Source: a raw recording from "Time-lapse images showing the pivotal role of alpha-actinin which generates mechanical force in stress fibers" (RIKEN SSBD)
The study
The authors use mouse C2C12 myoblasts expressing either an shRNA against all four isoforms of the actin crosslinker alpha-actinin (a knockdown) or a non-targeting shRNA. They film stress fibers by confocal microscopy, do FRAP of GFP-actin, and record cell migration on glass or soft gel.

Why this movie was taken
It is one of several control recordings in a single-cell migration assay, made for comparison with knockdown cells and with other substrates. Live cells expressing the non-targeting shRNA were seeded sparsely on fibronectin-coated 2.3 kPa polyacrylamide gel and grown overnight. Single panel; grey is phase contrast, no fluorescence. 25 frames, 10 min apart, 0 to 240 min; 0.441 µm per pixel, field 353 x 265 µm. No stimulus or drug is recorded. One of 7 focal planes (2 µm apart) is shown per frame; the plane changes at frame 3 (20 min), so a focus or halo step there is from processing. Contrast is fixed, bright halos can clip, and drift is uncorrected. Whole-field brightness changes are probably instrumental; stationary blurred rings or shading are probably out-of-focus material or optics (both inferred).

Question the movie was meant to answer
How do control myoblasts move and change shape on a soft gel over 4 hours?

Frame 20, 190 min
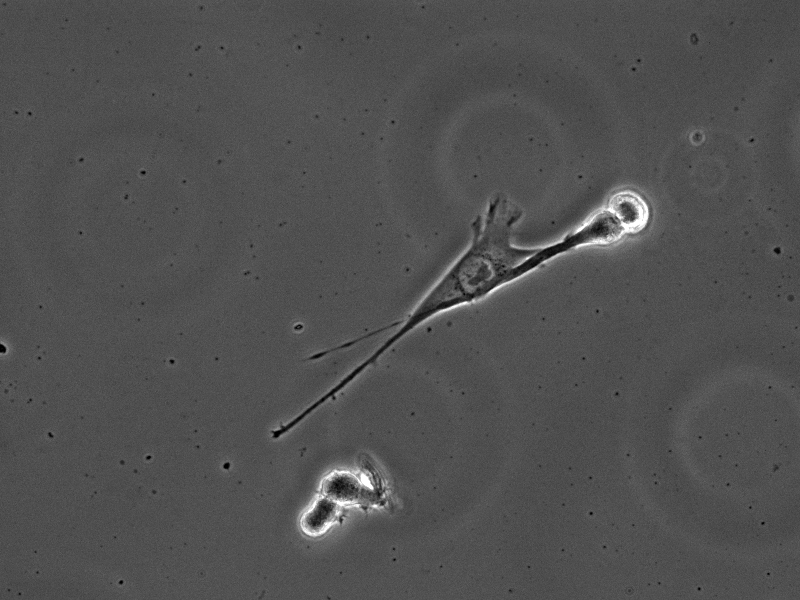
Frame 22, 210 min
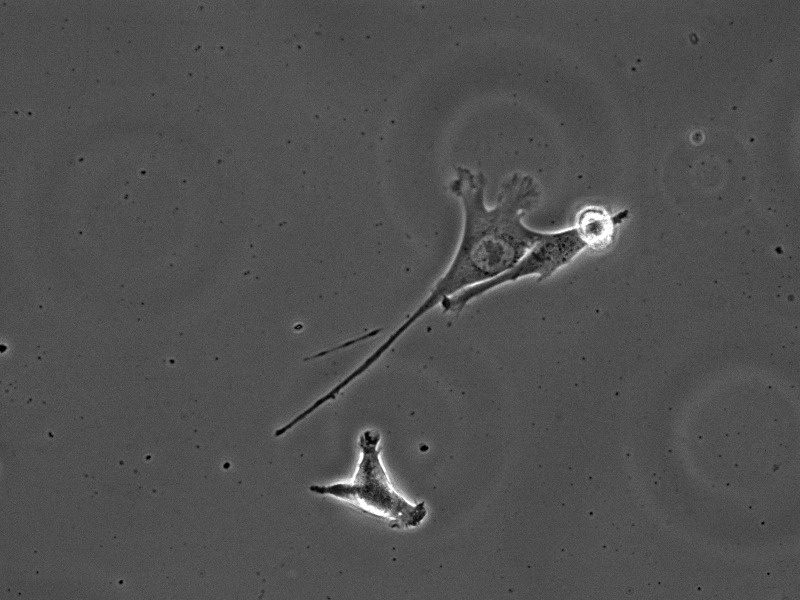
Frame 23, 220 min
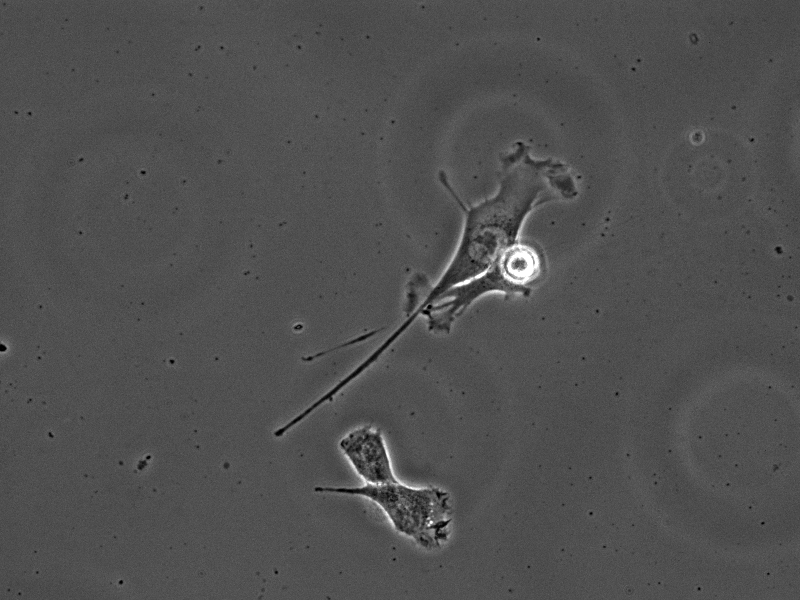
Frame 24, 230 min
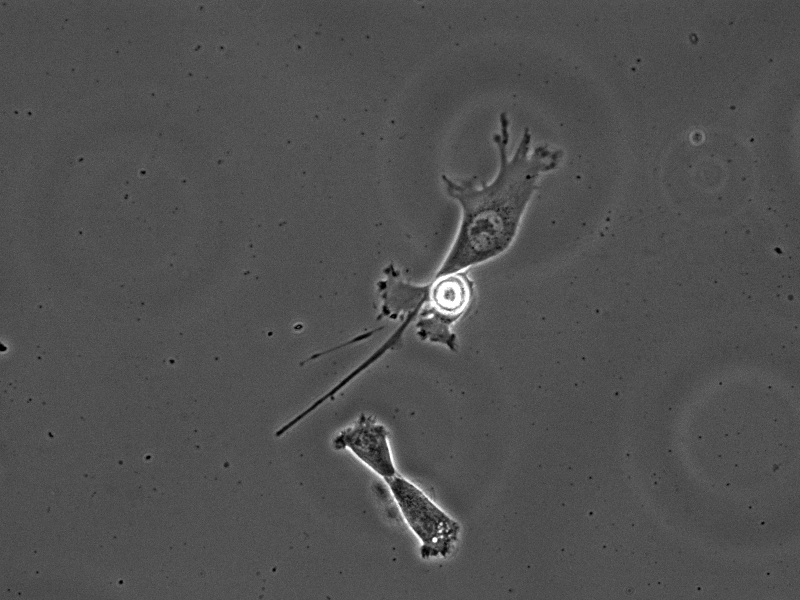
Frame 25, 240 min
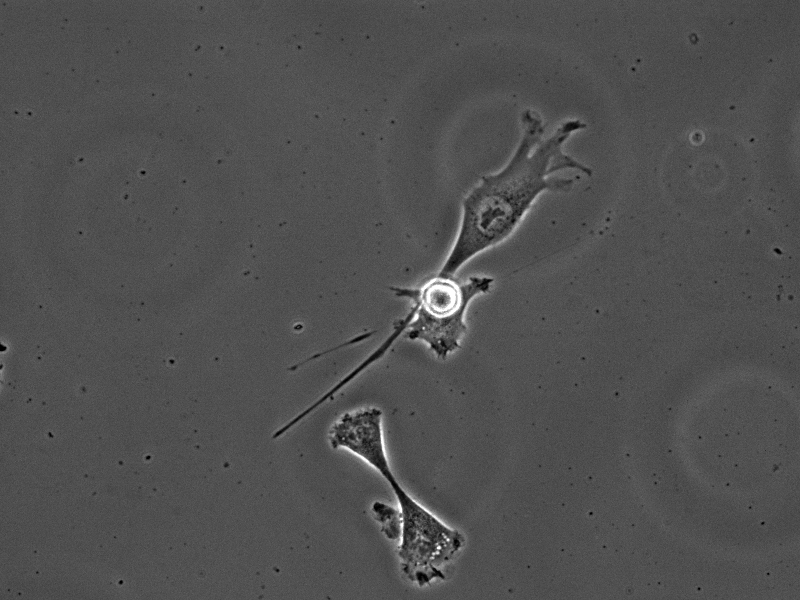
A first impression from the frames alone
A spherical daughter is carried about 75 µm in 30 min without spreading. Seen: the sphere shows no protrusion clearly its own, yet moves about 36 µm and then 33 µm in successive 10 min intervals, and only about 5 µm once spread lamellae surround its base. Its sister's flattened body contracts over the same interval. Inference: the sister tows or carries it through a midbody bridge, simple adhesion, or by bearing it on its dorsal surface. Contraction of shared cortex or recoil is also possible. This would let one sister decide where the other settles.

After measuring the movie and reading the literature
A round newborn cell rides its spreading sister
In one of four muscle-precursor divisions watched on a soft gel, a daughter cell that stayed round shifted about 76 micrometres in half an hour, probably, though not proven, as a passenger on its flat sister as the sister let go at the back and moved on.

A solitary C2C12 control cell rounds up at 170 min with one long process reaching down-left beside another cell. At 190 min it has two lobes: a bright sphere, and a darker lobe flowing into that process. The same geometry in 0204_4 at frame 12 gives two spread cells, so division is the sensible reading.

One daughter spreads along the old process. The other stays a sphere about 19 µm across until the movie ends 50 min later. It moves 10 and 7 µm, then 38 and 32 µm, then 6 µm in successive 10-min intervals, 76 µm net over the last 30 min. Background drift is negligible and the plane does not change after frame 3, so neither projection nor excerpting made the displacement. Showing one plane of seven does hide the height of the sphere, and 10-min sampling hides the path between frames.

It happened in 1 of 4 divisions. The same fit on the round daughters of the other three gives steps of 1.4-4.3 µm, and those flatten in place within about 20-30 min by eye. Other opened movies show no complete division in sampled frames.

The mechanism is untested. A focal series, labels or cutting the link would decide it, and none was available. What is seen favours release at the rear: a lamella and then a spike lie beyond the sphere; when the spike goes, the pair shortens from 90 to 55 µm, with the rear moving 47 and 30 µm over two intervals and the front only 11 and 15 µm (hand-picked landmarks). That fits a passenger on a sister that retracts her tail, but also fits the sphere retracting its own rear. My attempt to show the sister's edge passing under the sphere worked only partly at frame 21 and failed at frame 22. The faint trail on the vacated gel is visible but did not pass a line test. No nucleus is resolved in the flat part, so one cell with a raised body is not excluded. No stretched bridge is seen, so towing by a midbody is less likely.

The parts are known: cells in division attach weakly to matrix and adhere to neighbours and sisters (PMC10104879), and respreading daughters pull on each other (PMC9730121). Carriage of an unspread sister was not found in ten abstract-level searches, and the source paper was not reached. A single cell that never settles on film does not show that one sister decides where the other lives.

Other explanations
1. Retraction of the sphere's own rear (about 20%): the f21 lamella and f22 spike are the sphere's own, and their release lets cortex or bridge pull it in. For: they are on its far side; movement is mostly at the rear. Against: a second 32 µm step after the spike is gone; the sphere ends among forward lamellae.
2. One cell, not two (failed cytokinesis or re-fusion; the sphere is its raised body) (about 12%): for, no separate nucleus resolved in the flat part. Against: f20 matches f12 of 0204_4, which gave two cells; the sphere's estimated volume is about 0.6 of the mother's.
3. Towing by a midbody bridge (about 8%): for, cells newly divided. Against: no stretched bridge or gap seen, unlike the thin bridges in 0204_4 and 0204_5; a short hidden bridge is not excluded.
4. Carried by the upper, third cell (about 4%): close contact, but its body moves up-right while the sphere goes down-left.
5. Drift, plane switch or loose cell (about 1%): against, checks and continuous contact.

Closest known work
Nearest opened: PMC10104879 (passages): mitotic cells strengthen matrix adhesion poorly and adhere more to neighbours, including the two daughters before spreading. Same: a round daughter held to its sister rather than the gel is plausible. Differs: adhesion forces measured, no carriage.
PMC9730121 (passages), review: daughters pull on substrate and bridge as they respread and move apart. Differs: both spread and separate.
PMC5505699 (passages): mitotic daughters enter neighbours, including one daughter entering the other. Differs: engulfment in epithelial cells; none is seen here.
PMC5823655 (listing only): tension-induced abscission; not opened.
PMC11347286 (passages): likely context of the source study; no division result seen.
Left as new: one example of an unspread daughter displaced about 76 µm while in contact with its sister.

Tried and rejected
Drift and plane-switch artefact: rejected. Loose floating cell: rejected by continuity from the two-lobed f20. Stretched midbody tether: looked for, none seen. Nucleus in the flat sister: not resolved, left open. Sister's edge through the sphere: partial at f21, failed at f22. Trail along the vacated path: visible by eye at high contrast, not confirmed by a line test (earlier frames could not serve as control because cell covered the line). First comparator tracking by blobs failed to separate sisters; repeated by ring fit, it found steps of 1.4-4.3 µm. Ten searches found no matching report; an eleventh was refused.

